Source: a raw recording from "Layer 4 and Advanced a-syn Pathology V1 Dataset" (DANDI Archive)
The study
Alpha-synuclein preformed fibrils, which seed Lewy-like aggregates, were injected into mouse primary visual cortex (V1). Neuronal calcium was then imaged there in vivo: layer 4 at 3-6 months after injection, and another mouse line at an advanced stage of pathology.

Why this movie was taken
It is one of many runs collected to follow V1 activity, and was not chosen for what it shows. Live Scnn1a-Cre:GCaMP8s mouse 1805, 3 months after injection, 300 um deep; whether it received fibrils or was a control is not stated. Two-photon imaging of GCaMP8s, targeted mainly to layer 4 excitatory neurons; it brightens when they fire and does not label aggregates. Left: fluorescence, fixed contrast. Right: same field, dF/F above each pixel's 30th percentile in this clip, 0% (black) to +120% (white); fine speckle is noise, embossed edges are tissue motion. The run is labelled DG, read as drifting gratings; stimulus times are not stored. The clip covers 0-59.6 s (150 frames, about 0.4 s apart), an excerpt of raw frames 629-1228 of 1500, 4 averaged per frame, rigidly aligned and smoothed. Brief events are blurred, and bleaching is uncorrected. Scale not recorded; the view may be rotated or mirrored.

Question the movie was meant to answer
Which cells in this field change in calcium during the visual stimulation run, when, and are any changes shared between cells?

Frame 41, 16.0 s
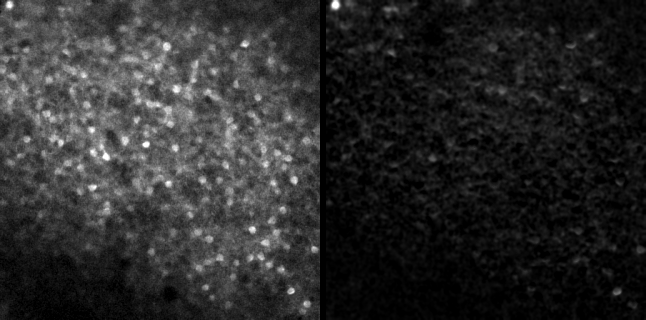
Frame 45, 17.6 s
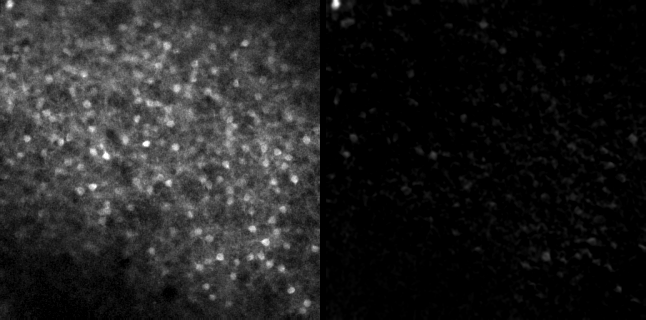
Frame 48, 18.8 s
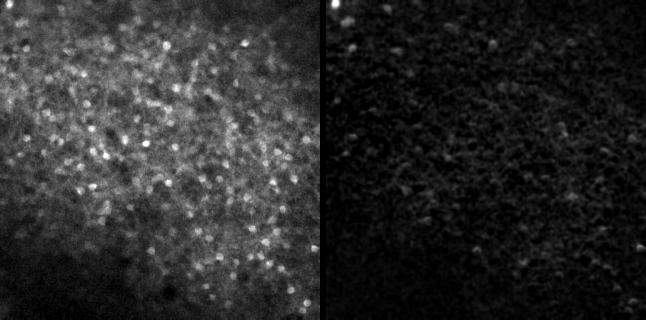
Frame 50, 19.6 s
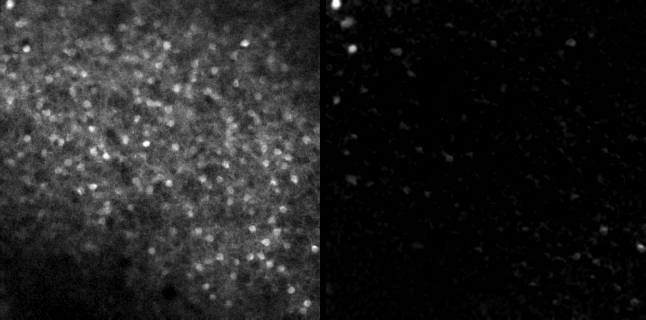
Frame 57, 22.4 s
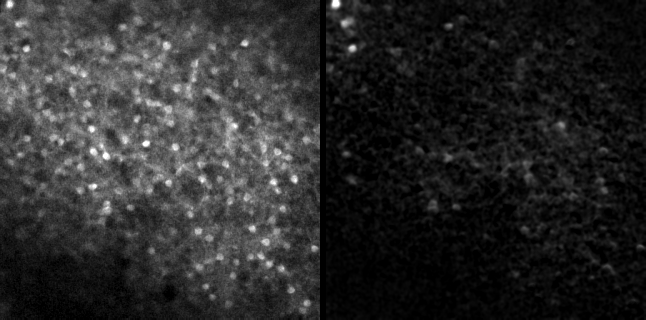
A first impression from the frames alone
The same corner of layer 4 is recruited at about 15.2, 35.6 and 54.8 s, a possible hidden 20 s recurrence. Seen: several neurons in this corner brighten together over locally raised neuropil at 15.2 s, again at 35.2-35.6 s and again at 54.8-56.0 s, with weaker activity between. The gaps are about 20 and 19 s. The notes describe these as separate local volleys and report no clear rhythm for the whole field, but did not compare this region with itself. Broader events also fall near this spacing (6.4 and 26.4 s, then the 46.4 s onset; 11.6-12.0 and 31.2-32.0 s). Inference: a grating sequence repeated in fixed order would recruit one local population once per cycle, which could recover stimulus structure without stimulus times. A slow intrinsic or arousal rhythm would fit too. Only three occurrences are available, and among many events some coincidences are expected.

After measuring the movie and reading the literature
Hidden 4-second stimulus beat, not 20-second corner rhythm
One corner of this mouse's visual cortex does light up three times about 20 s apart, but no single cell clearly joins all three and equally large bursts fall between; the clearer hidden rhythm is a 4-second beat in about a third of cells, probably the grating presentations.

No stimulus log exists for this movie, so what drives the cells is inferred.

The first reader saw the lower-right corner of a layer 4 field brighten at about 15, 35 and 55 s and suggested a repeating 20-s stimulus cycle. The episodes are real: several cell bodies rise together for a few frames, with some local haze. The account built on them mostly fails. The corner has volleys as large at about 27 and 31 s, and six random volleys would contain such a triple about one time in five. None of 86 corner cells joined all three episodes at any of four thresholds, and the third shared none with the others; a looser measure found one of 23. The first two do share up to four cells, more than chance at two of the four thresholds, but the 31-s volley shares about as many with them.

A firmer pattern appeared after removing local neuropil and the signal common to all cells. In this clip 78 of 249 cells recur at 4.0 s beyond their own shuffled level, where 2.5 are expected; 92 of 227 and 46 of 239 do so in the other two runs of this mouse. The spontaneous run, another animal, shows no population beat. Nor is it clear in the two other mice shown gratings, so the claim covers one mouse. The grating cycle is the likeliest cause.

Could processing have made it? Frame averaging and excerpting were the same for the spontaneous run, which lacks the beat. It scales with brightness, arguing against monitor light, and survives regression of residual shift and global signal. But frame sharpness, and in this clip sideways shift, carry some power near 4 s, so focus movement in step with the stimuli remains possible. Runs do not share an onset phase on the frame clock, and the pooled onset signal of the main clip does not itself peak at 4 s.

Twenty seconds is five such cycles. Population similarity at that lag is raised in this clip (p=0.016 corrected) but not significantly in the other two runs after correction. It is not raised at 40 s, whereas a planted 20-s cycle in a tenth of cells is. A strict 20-s loop is therefore poorly supported, though a sparse or adapting one is not excluded.

No paper for this dataset was found. The nearest opened work images Scnn1a-Cre layer 4 cells during eight-direction gratings; widespread responses and weak clustering of tuning are also known. What is left is practical: a probable 4-s stimulus period readable from one mouse's cells. Full runs and the stimulus log would settle it. Nothing here bears on alpha-synuclein.

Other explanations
1. Fixed grating order repeating every 20 s (first reader). For: five-slot similarity p=0.0016 (0.016 corrected) in the main clip; cell sharing between episodes 1 and 2. Against: none at ten slots in any of three 1805 runs (p 0.94, 0.47, 0.41); a planted 20-s cycle in 10% of cells gives 0.043 at five slots and 0.071 at ten, against the real -0.014 and -0.123; third episode shares no cell by the strict measure. About 0.08; adaptation or a sparser cycle could hide it.
2. Pseudo-random or longer order (for example eight directions, 32 s) with similar gratings five slots apart. For: single-cell ACF is largest at 32 s in rec_16239308 and rec_16239317; eight-slot p=0.015 in the former. Against: no 32-s excess in the main clip, and p=0.37 in rec_16239317. About 0.35 as source of the weak five-slot effect; chance about 0.35.
3. Slow intrinsic or arousal rhythm. For: a 20-s component in main global neuropil. Against: only three cycles, coarse Fourier bin. About 0.1.
4. Motion, focus or light makes the 4-s beat. For and against above. About 0.1.
5. Artefact makes the corner volleys. Cell-shaped, several frames, residual shift at most 0.5 px; embossing adds haze at 54-56 s. Below 0.05.
6. Fibril pathology. Untestable; treatment not recorded.

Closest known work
Nearest: PMC6971207 (opened, passages): layer 4 calcium imaging in Scnn1a-Cre mice; eight grating directions, 3 s with 5 s grey, pseudo-random in blocks. Same cell class and stimulus kind; differs in timing (8 s), indicator, and known stimulus times. Left as new: only that a 4.0-s period can be read from single cells of one mouse without a stimulus log.
PMC7092962 (opened, passages): about 90% of layer 4 cells respond to drifting gratings; predicts widespread locking, does not recover a hidden clock.
PMC4974656 (opened, passages): weak local clustering of tuning (about 40 um) in mouse V1; a known reason for neighbours firing together, no recurrence over time.
PMC8643497 (opened, passages): fibril-seeded mice, somatosensory layer 2/3, more activity and synchrony; other area and age, no such recurrence in the passages read.
PMC8397750 (abstract only): V1 responses vary strongly across trials.

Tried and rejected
Percentile-filtered population similarity gave 20 s at z about 5 in the main clip but also odd 6 s and 30 s peaks in several movies; dropped. In the next lag curve, which subtracted each cell's own autocorrelation, 20 s had only a small excess. Gaussian high-passed trial correlations have built-in negative lags; replaced by onset vectors with trial-order permutation. Light leak suspected from dim pixels, not supported by scaling. Cell matching across runs failed (r -0.08, 0.10). Coherent population spectrum in the main clip peaked at 2.45 s, not 4.0: the beat there is carried by cells at differing phases (R=0.2). Onset phases on the absolute frame clock differ between runs (1.65, 2.21, 2.80 s), so a common stimulus start was not confirmed. Corner onsets alone gave 4-s vector strength 0.45 over 36 onsets (0.38 over 26 distinct times) and their best period was about 26 s. Planted volleys were found in 7/30, 23/30 and 25/30 trials at amplitude 0.2, 0.4, 0.6, so weak recurrence could be missed. The cell shuffle is slightly lenient (8 of 253 in the spontaneous run against 2.5 expected).

